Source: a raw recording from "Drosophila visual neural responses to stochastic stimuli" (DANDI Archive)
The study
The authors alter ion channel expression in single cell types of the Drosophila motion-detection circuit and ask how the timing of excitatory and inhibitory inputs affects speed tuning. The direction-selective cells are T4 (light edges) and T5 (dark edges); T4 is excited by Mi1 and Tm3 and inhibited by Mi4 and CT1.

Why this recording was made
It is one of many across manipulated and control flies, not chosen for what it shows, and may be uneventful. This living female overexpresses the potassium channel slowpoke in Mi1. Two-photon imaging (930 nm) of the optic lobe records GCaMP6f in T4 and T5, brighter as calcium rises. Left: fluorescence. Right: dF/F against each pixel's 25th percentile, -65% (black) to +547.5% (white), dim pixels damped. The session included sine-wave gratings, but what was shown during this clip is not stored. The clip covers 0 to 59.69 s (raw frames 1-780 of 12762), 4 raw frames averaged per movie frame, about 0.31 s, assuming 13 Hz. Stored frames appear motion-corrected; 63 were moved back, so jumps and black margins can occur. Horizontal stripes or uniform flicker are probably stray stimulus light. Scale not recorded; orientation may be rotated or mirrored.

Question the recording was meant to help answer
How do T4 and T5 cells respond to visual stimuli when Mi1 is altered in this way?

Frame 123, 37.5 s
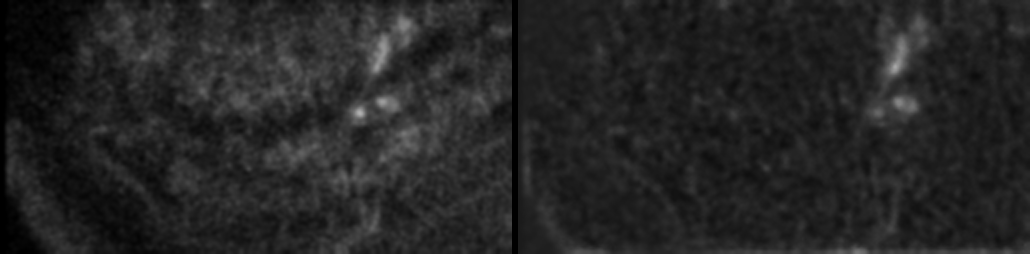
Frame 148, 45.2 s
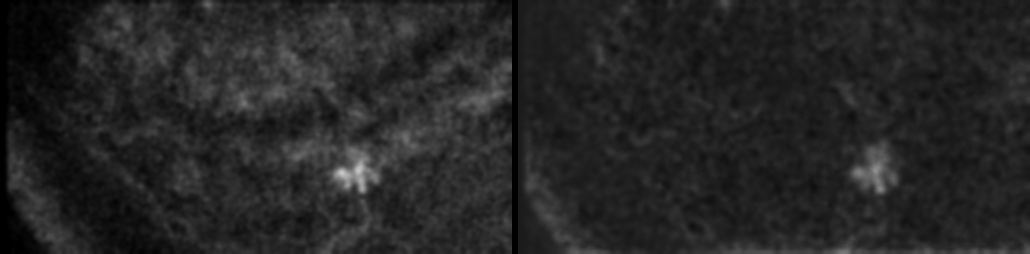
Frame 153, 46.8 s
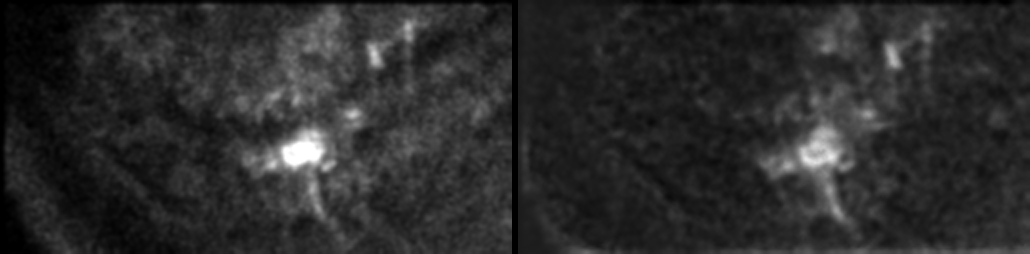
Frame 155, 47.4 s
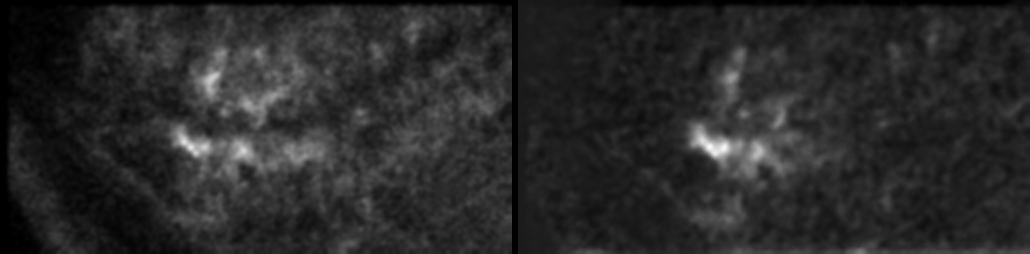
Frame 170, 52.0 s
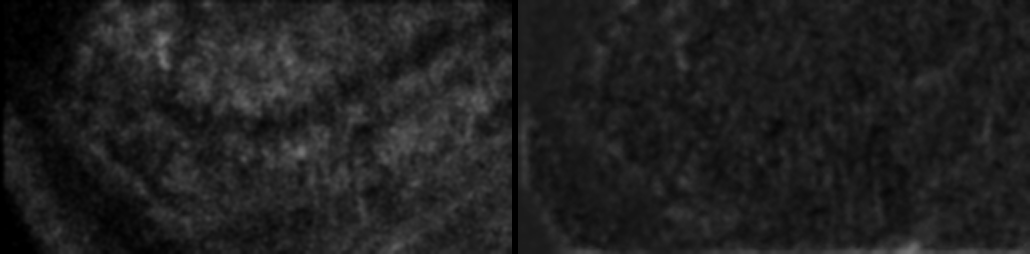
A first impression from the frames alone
Two supposedly isolated events occur at the same delay after successive outward waves. Seen: upper-band processes and spots across the gap brighten at 37.2-37.8 s, roughly 1 s after pass 3 ends, and a similar upper group and cross-gap patch are bright at 49.2-49.8 s, roughly 1 s after pass 4 ends. The two events are about 12 s apart, the same spacing as the waves. The notes read both as local or spontaneous. Inference: they may be locked to the stimulus, for example to an edge leaving the screen, an epoch change, or a second feature in another part of the visual field. Two instances could still be coincidence.

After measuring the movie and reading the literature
A late second flash follows two sweeping waves
In one fly, a small patch of motion-detecting nerve endings lit up again about 3.4 seconds after each of two successive waves of activity, but five other flies showed nothing similar, so this may be a local response to the stimulus or a coincidence.

Two tests that would decide this could not be run: aligning the signal to the rest of the recording, and checking the stimulus file. A third, repetition in other flies, came out against it (0 of 5). The claim is therefore limited to two events in one fly.

T4 and T5 terminals are laid out by visual position, so an edge crossing the screen lights a wave across the tissue. This clip contains four clear waves, two rightward (about 11-13 and 23-25.5 s) and two leftward (34-36 and 46-48 s). Waves at similar times occur in the other flies, so they follow a shared stimulus. Slow background changes suggest light and dark edges in alternation (inference). Edge probes are standard for picking T4/T5 terminals.

The reader saw a group at the right of the field brighten after each leftward wave. That is real for 2 of 2 leftward waves. The upper process reaches 139% dF/F at 37.5 s and 167% at 50.2 s, against a MAD of 22.7%, and the raw panel agrees. The same process also fires as each wave enters, and the second response follows by 3.42 and 3.37 s.

Several parts weaken. The group is not otherwise silent; it responds more strongly at 46.5 s than in the second event. The cross-gap spots and cross-gap patch are mostly different structures (Jaccard 0.22). The second event overlaps activity at left and a small image change. The rightward waves have no clear match.

Shift tests are suggestive only. The single trace gives 5.1%. Counting all blocks, the true alignment is the best of 26 shifts, the most that test can show, but the blocks form one cluster. Off-wave bursts before 33 s favour coincidence; near-silence at 38-44 and 51-56 s opposes it. No block in five other flies has second peaks after both waves, while the same measure finds six here. Other fields of view differ, so that absence is weak. An edge leaving the screen fits poorly, since the event sits where the wave enters.

My best reading is a stimulus-linked second response in a small part of visual space (0.48), with coincidence close behind (0.35). What triggers it is untested. A rebound caused by slowpoke in Mi1 is unlikely: two other Mi1-Slo flies lack it. The source paper could not be opened, and searches found no report. The nearest opened paper, PMC13211874, explains the waves, leaving only this delayed event unexplained.

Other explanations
Coincidence of locally irregular T4/T5 activity (0.35). For: off-wave bursts at 14-20, 22.5 and 28-32 s in this fly; post hoc choice of ROI and lag; different cross-gap structures; shift tests only 0.04-0.05 on effectively one pair. Against: those bursts are before 33 s, and the post-wave intervals in question are nearly silent otherwise; near-identical lag.
Intrinsic after-response such as rebound, possibly altered by Mi1-Slo (0.10). For: the same process fires in the wave and again 3.4 s later. Against: 6 of the roughly 350 blocks responding to each wave; 0 in two other Mi1-Slo flies; absent after wave 2.
Edge leaving the screen (a version of the stimulus reading, disfavoured): the event lies at the entry side, whereas an exit should excite the left end where the wave finished (inference). An epoch change: no clear background step.
Motion, focus or frame shift (0.07). Against: event 1 has no image change; brightening is confined to thin processes. For: event 2 coincides with a 1-2 px shift and lower image correlation, so event 2 may be partly affected. Averaging four raw frames, 1 px smoothing, and the percentile baseline cannot create a raw-panel doubling; it is a single-plane recording, not stated to be a projection.

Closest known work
Nearest: PMC13211874 (opened, passages). Same kind of experiment: T4/T5 recordings start with ON and OFF edges moving in four directions at 20 deg/s, used to pick axon terminals. This accounts for the waves. Different: other manipulation and protocol, and the passages read show no late local second response. What is left as new is only the 3.4 s second event, 2 instances in 1 fly.
PMC10522332 (opened, passages): T4/T5 ROIs classified by light versus dark edges; three screens over 270 degrees. Supports the edge reading; this event is not in the passages read.
PMC5047565 (opened, passages): T4/T5 terminals form a topographic direction map; explains position-dependent activation, no delayed second response seen.
PMC5582866 (opened, passages): receptive fields and delay-based direction selectivity with 472 ms stimuli; the 3.4 s lag is far longer.
Searches on after-responses and spontaneous activity: no title or opening described the event.

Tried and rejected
Motion as sole cause: phase correlation and image correlation clear event 1; event 2 is not fully cleared. Display scaling: raw left panel agrees. A population-wide event at 37.5 and 49.9 s in other flies: small bumps in the active-pixel fraction in some traces did not survive block peak counting (0, 2, 0, 0, 1 blocks at 36.9-38.2 s and 0, 1, 3, 0, 0 at 49.1-50.4 s; main 12 and 20). In main, those counts are themselves not unusual against its other quiet windows (0.40 and 0.25 of windows reach them). Background step marking an epoch change: none clear. Source paper: not readable. Later waves: not in the clip.

